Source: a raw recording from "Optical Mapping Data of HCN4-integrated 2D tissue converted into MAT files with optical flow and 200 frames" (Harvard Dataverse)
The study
High-speed optical mapping of cultured 2D cardiac tissue described as HCN4-integrated (HCN4 is a pacemaker channel). The project README lists neonatal rat ventricular cardiomyocytes and calcium imaging; both are inferred to apply here. The deposit holds 25 recordings, cut into half-overlapping 200-frame files with optical-flow variables (not shown); its purpose is not stated. File-name code 1 is undocumented, perhaps dish or camera position; most recordings sharing a code appear to be repeats of one tissue.

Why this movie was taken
No specific reason is recorded, and it was not chosen for its content. Single grey panel of the authors' normalised signal; brighter means higher intracellular calcium (inferred). It shows change over time, not anatomy or single cells. Baseline was removed, apparently by a temporal high-pass filter, so darkening after a bright phase and slow recovery can be filter effects; dark grey can be resting tissue or no tissue. A 3 x 3 pixel spatial filter is listed. 300 frames, each the mean of two, cover stored frames 201-800 of 4000; 164 x 164 pixels enlarged 2x; fixed contrast -0.4 to 1.0. Unknown: frame rate, pixel size, indicator, HCN4 cell location, pacing or drugs.

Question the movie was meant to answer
None is stated; a neutral one is how does the calcium signal vary across the field and over time?

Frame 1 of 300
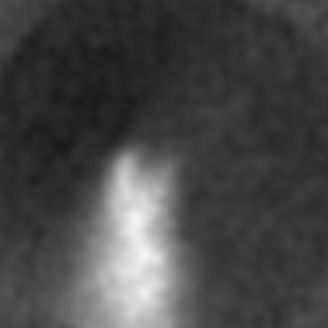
The tissue is a cultured sheet of cardiac muscle, probably neonatal rat ventricular myocytes, with the pacemaker channel HCN4 introduced into cells whose location is unknown. In such sheets, each action potential opens L-type calcium channels, the entering calcium triggers release from the sarcoplasmic reticulum through ryanodine receptors, and SERCA and the sodium-calcium exchanger then clear it. Gap junctions carry depolarising current to neighbours, so excitation travels as a wave followed by refractory tissue. HCN4 passes an inward current at negative voltages, which can push cells toward firing spontaneously. The recording can show where calcium waves arise, how they travel and whether they repeat.

At this moment only part of the sheet is active: calcium is high in a band of myocytes running from one edge of the field to near its middle, where it stops at a blunt, notched end. The rest is at low signal, lowest on one side of and beyond that end, perhaps because those cells were recently active and the baseline filter has undershot. A band ending inside the tissue could be the free end of a broken wave, as in re-entry, or a wave meeting refractory or poorly coupled cells. One frame gives no direction of travel, so this remains open.

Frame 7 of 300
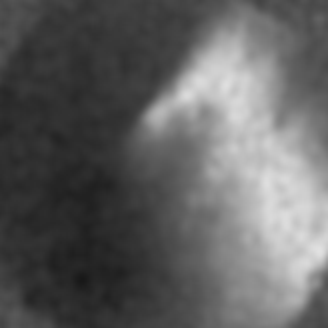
The calcium wave is pivoting about its inner end, which favours a broken wave starting a re-entrant turn over one simply stopped by a block. Myocytes on one flank of the original band switch on in sequence as the front sweeps toward the sheet's margin, while cells behind it lose calcium gradually, consistent with fast release followed by slower SERCA and exchanger clearance. Meanwhile the inner end shifts only a short way and hooks round, so the active band now bends counterclockwise around the middle of the field. Probably, strong curvature there spreads depolarising current over too many resting cells, slowing the front, while the outer wave runs ahead.

The front advances in steps with notches between them, suggesting uneven coupling or cell alignment. The hook is entering the low-signal region, which fits tissue that was active earlier and has regained excitability. A full rotation has not yet been seen, and HCN4's role is unknown.

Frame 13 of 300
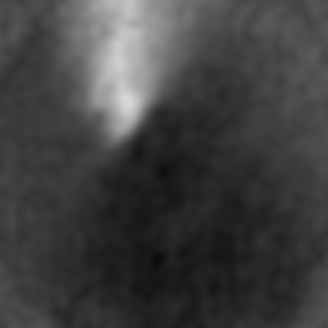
The wave keeps turning counterclockwise around its inner end, strengthening the case for re-entry, though a full circuit is still not shown. The outer arm runs to a sharp, straight limit where signal stops, probably the edge of the cell sheet, and dies there with no excitable cells beyond. Only the inner part survives, swinging through the quiet myocytes ahead of it while calcium behind falls into a low wake.

The inner end stays almost fixed for most of the swing, its tip thin and weak, then brightens and extends toward the cells it has yet to reach. Active cells there abut the wake along a sharp diagonal edge, roughly where the front had earlier lain. This suggests a line of block, with excitation passing along one side and returning along the other. The line may be refractory cells or poor coupling; a later turn at the same site would favour a fixed structure.

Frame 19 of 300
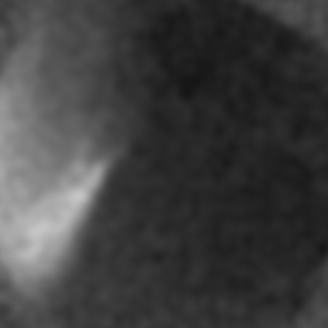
The broken wave continues its counterclockwise turn, now travelling along one side of the proposed line of block. The outer arm reaches the sheet's curved margin and lights the cells there, then the front runs down between that margin and the line. Two prongs lead the way and the notch between them soon fills, so myocytes there fire late rather than failing to fire.

Beside the line, active cells keep a sharp diagonal flank that creeps only slightly sideways while the front advances much further along it. Current is therefore probably not exciting the far side, either because those cells are still refractory or because coupling across the line is weak. The inner end has moved along the line, favouring an extended pivot over a fixed point. Calcium falls behind the front, while the far-side tissue drifts back from its low signal, though baseline filtering may contribute. Whether the wave can round the line's end and re-excite that tissue is still untested.

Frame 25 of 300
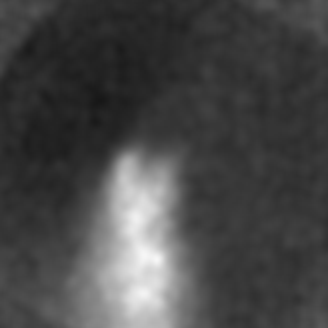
The broken wave closes its first full circuit, which makes re-entry the best explanation of the rhythm: at frame 25 the myocytes of the starting site again form the notched band of frame 1, about 24 frames later and at almost the same strength. To get there, the front rounds the lower end of the proposed line of block. It crosses the outer part of the diagonal flank, so that part was a slow front and not a permanent barrier, while the stretch beside the inner tip is not crossed.

Myocytes beyond the flank switch on first far from the pivot, toward the outer end of the arm, while the inner tip barely moves. The arm therefore swings upright like a clock hand, then broadens as the front pushes into quiet tissue. Near the pivot, a few active cells probably supply current to too many resting neighbours, delaying their firing. Late in the interval a second prong appears ahead of the tip, leaving a notch of cells not yet active, consistent with uneven coupling or recovery. Calcium on the side just passed falls into a low wake.

These cells give a stronger signal than those across the core, as they already did at frame 1. That points to a regional difference in calcium release, dye loading or normalisation more than to longer rest. One circuit does not yet show that the rhythm is stable.

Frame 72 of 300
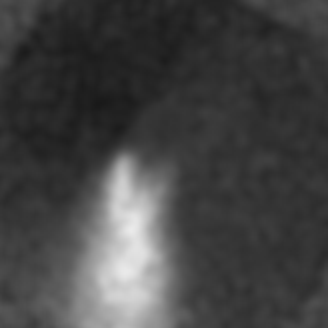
The sheet now sustains stable re-entry: after the first circuit closed near frame 25, the calcium wave makes about two more counterclockwise turns. Cells at the starting site fire every 23 to 24 frames, with little drift between matching states. Each myocyte recovers excitability before the front returns, so the wave can feed itself without a pacemaker source; HCN4 may influence recovery, but this cannot show it.

The inner end runs up one side of a short diagonal line near the centre, rounds its far end and returns down the other side. The sharp diagonal edge recurs there, supporting an extended line of block as the core. Along the line itself the calcium signal reaches less than half the level on either side, with two small rises per turn as the wave passes on one flank and then the other. The core cells are therefore probably not fully excited, although spatial filtering could mix the two flanks. The forked tip and its notch also return in place, suggesting lasting local differences in coupling or alignment, although a functional block of repeatedly refractory cells could likewise hold the core steady.

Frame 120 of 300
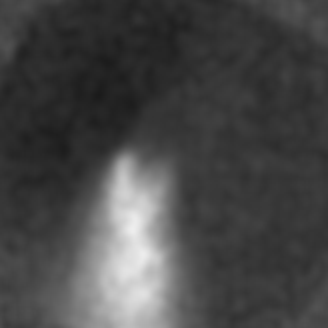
The sheet remains locked in the same re-entrant circuit, with the wave making about two more counterclockwise turns around the same short diagonal core. On successive passes the forked tip, its notch and the diagonal edge return almost in place, so the circuit has neither drifted nor broken up. Myocytes on the leading flank are slightly further into activation at each 24-frame comparison, which fits a period just under 24 frames and does not require the rhythm to be speeding up.

Calcium signals reach similar strength on these consecutive turns, with no strong-weak alternation. This suggests that calcium release recovers and SERCA reloads the stores to much the same extent each cycle, although normalisation could hide slow changes in amplitude. Such repeatability could come from anchoring at a fixed patch of weak coupling, or from a stable functional core. Other recordings of what appears to be the same sheet favour the second: there the wave turns about a different site, and the cells at this one give a full calcium signal. No separate focus appears across the turns shown, so HCN4 pacemaking is not needed to explain the rhythm.

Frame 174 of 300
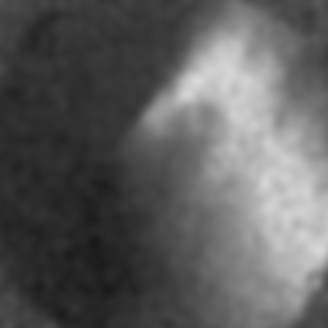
The same calcium wave keeps re-entering, making a little over two further counterclockwise turns with no visible drift or break-up. Two turns after the last note, myocytes again form the forked tip and notch, activating only slightly earlier than an exact 24-frame rhythm would predict. Signal strength stays similar, so calcium release and store refilling still seem to keep pace, and no separate focus intrudes.

One turn also shows that the wave changes shape as it circulates. Its active arm narrows when crossing the sectors at either end of the core, then broadens along the core's long sides. Width depends on both speed and calcium duration, but away from the core the calcium signal stays above half its peak for about four frames almost everywhere. The width therefore mainly reports conduction, which is slower across the diagonal axis and faster along it, as in aligned cardiomyocytes with stronger end-to-end coupling. Tissue geometry and front curvature could contribute. Such alignment could explain the elongated core, but cell orientation is not visible here, and an anchoring defect remains unproven.

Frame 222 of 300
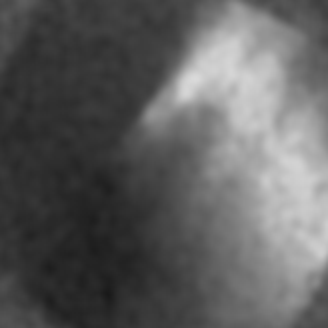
The re-entrant wave completes two more counterclockwise turns around the same diagonal core, without visible drift, break-up or a competing source. Two cycles after the last note, the inner tip hugs the same diagonal edge at similar strength, while the outer flank reaches slightly farther along the sheet's straight margin. That small phase advance again fits a steady period just under 24 frames.

Within a turn, myocytes on the trailing side of the core stay above half their peak calcium signal for only about four of the 24 frames, and above a quarter of it for six or seven, then remain low until the front returns. This hints at an excitable gap of recovered tissue ahead of the wave, which would help it persist; calcium is only an indirect guide to refractoriness, and baseline filtering may shorten the apparent signal. One small patch there briefly gives an especially strong signal, but it is quiet before the front arrives and fires in sequence with its neighbours, so it follows the wave and does not act as a pacemaker.

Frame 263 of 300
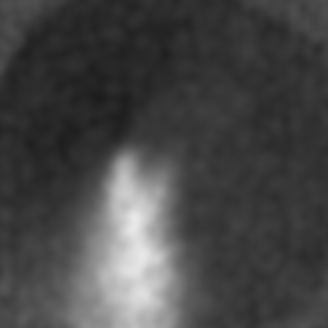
The sheet has made a little under two more turns of the same counterclockwise re-entry, with no visible change in path, direction or rhythm. Myocytes at the forked tip and notch reach almost the same state, at similar strength, 24 frames apart, the later pass being slightly ahead. That again fits a steady period just under 24 frames, with calcium release and store refilling keeping pace.

Following the leading flank through this turn strengthens the case for direction-dependent conduction. In equal times, the front covers roughly twice the distance along the core's two long sides as it does creeping sideways across the sectors at its ends. Different calcium clearance cannot by itself explain a difference in front speed, so the narrow arm at the ends partly reflects slow activation. Cell alignment with stronger end-to-end coupling is the likely cause, but front curvature or patchy coupling could also contribute. No independent focus appears, so HCN4's role remains unknown.

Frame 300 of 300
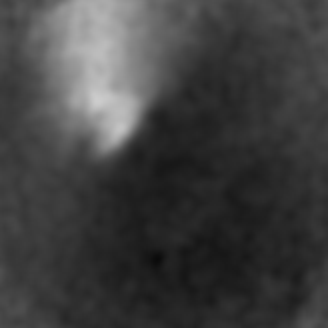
The sheet completes about one and a half more counterclockwise turns, and its re-entrant circuit survives to the end of the movie without visible drift, break-up or a rival focus. One cycle back, myocytes formed almost the same arm and tapered tip beside the diagonal core, with the outer flank now only slightly ahead. A steady period just under 24 frames gives roughly twelve and a half turns over the whole movie, so calcium release, store refilling and excitability keep recovering in time.

The strong patch noted at frame 222 peaks as the wave passes, then becomes the darkest spot in the wake. Its cells may have larger calcium transients followed by filter undershoot, or normalisation may exaggerate both extremes there.

Throughout, re-entry accounts for the rhythm. This movie alone cannot say whether the core is structural or functional. In other recordings of apparently the same sheet the core lies elsewhere with a similar slant, so a functional line of block in direction-dependent tissue is more likely than a fixed dead patch. Whether HCN4 helped start or tune the circuit remains unknown.

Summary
The sheet of cardiac muscle, probably neonatal rat ventricular myocytes, sustains one re-entrant calcium wave. Gap junctions pass depolarising current to neighbours. In such cells, each action potential triggers calcium release from the sarcoplasmic reticulum, then SERCA and the exchanger clear it, so tissue behind the wave can recover before the front returns.

The wave is already running at frame 1, so its origin is not recorded. It turns counterclockwise about a short diagonal core: by frame 13 the outer arm has died at the sheet's edge, by frame 19 the inner part runs along one side of the core, and near frame 25 the starting cells fire again, closing the first circuit. The kymograph then shows 12 evenly spaced returns, the last near frame 288. The period is 23.8 frames, with about twelve and a half turns in all. No drift, break-up, strong-weak alternation or competing focus appears; the signal fades by only about 5%, which bleaching or normalisation could explain. Calcium release and refilling seem to keep pace, and HCN4 pacing is not needed to explain the rhythm.

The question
The movie answers the neutral question clearly for pattern and relative timing, and only partly for mechanism. Calcium varies as a rotating arm: cells fire in sequence around the core, stay above half their peak for about four frames almost everywhere, then fall into a low wake. Along the core itself the signal is less than half that on either side. Frames 1, 19, 222 and 300 catch different phases, while frames 1 and 72 match in path and forked tip. The kymograph shows the repetition at one site. The signal is stronger in some sectors than others, but normalisation prevents comparing true calcium levels. Unknown frame rate and pixel size rule out absolute rate or speed, and HCN4's contribution is untested.

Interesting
1. The front travels roughly twice as fast along the core's axis as across it, within or a little above the ratios of 1.4 to 2.2 reported for deliberately aligned neonatal rat cultures, where unpatterned ones are nearly uniform (PMC4459200). Three other recordings of apparently the same sheet show a similar fast axis and a similarly slanted core, but at other sites, up to a quarter of the field away, while the cells of this core give a strong signal. A functional line of block in aligned tissue is therefore more likely than a fixed dead patch. The asymmetry is fairly certain, alignment is inferred. Pacing from several directions, then staining actin and connexin 43 in the same dish, would test it.

2. One small patch is brightest during activation and darkest in the wake on every turn, and in the other three recordings too, although it fires in sequence with its neighbours. Its cells may have larger calcium transients, or normalisation and filtering may exaggerate both extremes. Repetition is certain, biology uncertain. Compare raw ratiometric calcium, and map HCN4 and cell density there.

3. Myocytes stay quiet for much of each cycle, suggesting an excitable gap that stabilises re-entry. Confidence is moderate, because calcium does not report refractoriness directly. Simultaneous voltage mapping with premature stimuli would measure the gap. Adding an HCN blocker such as ivabradine, with HCN4-free sheets as controls, would test whether HCN4 alters it.

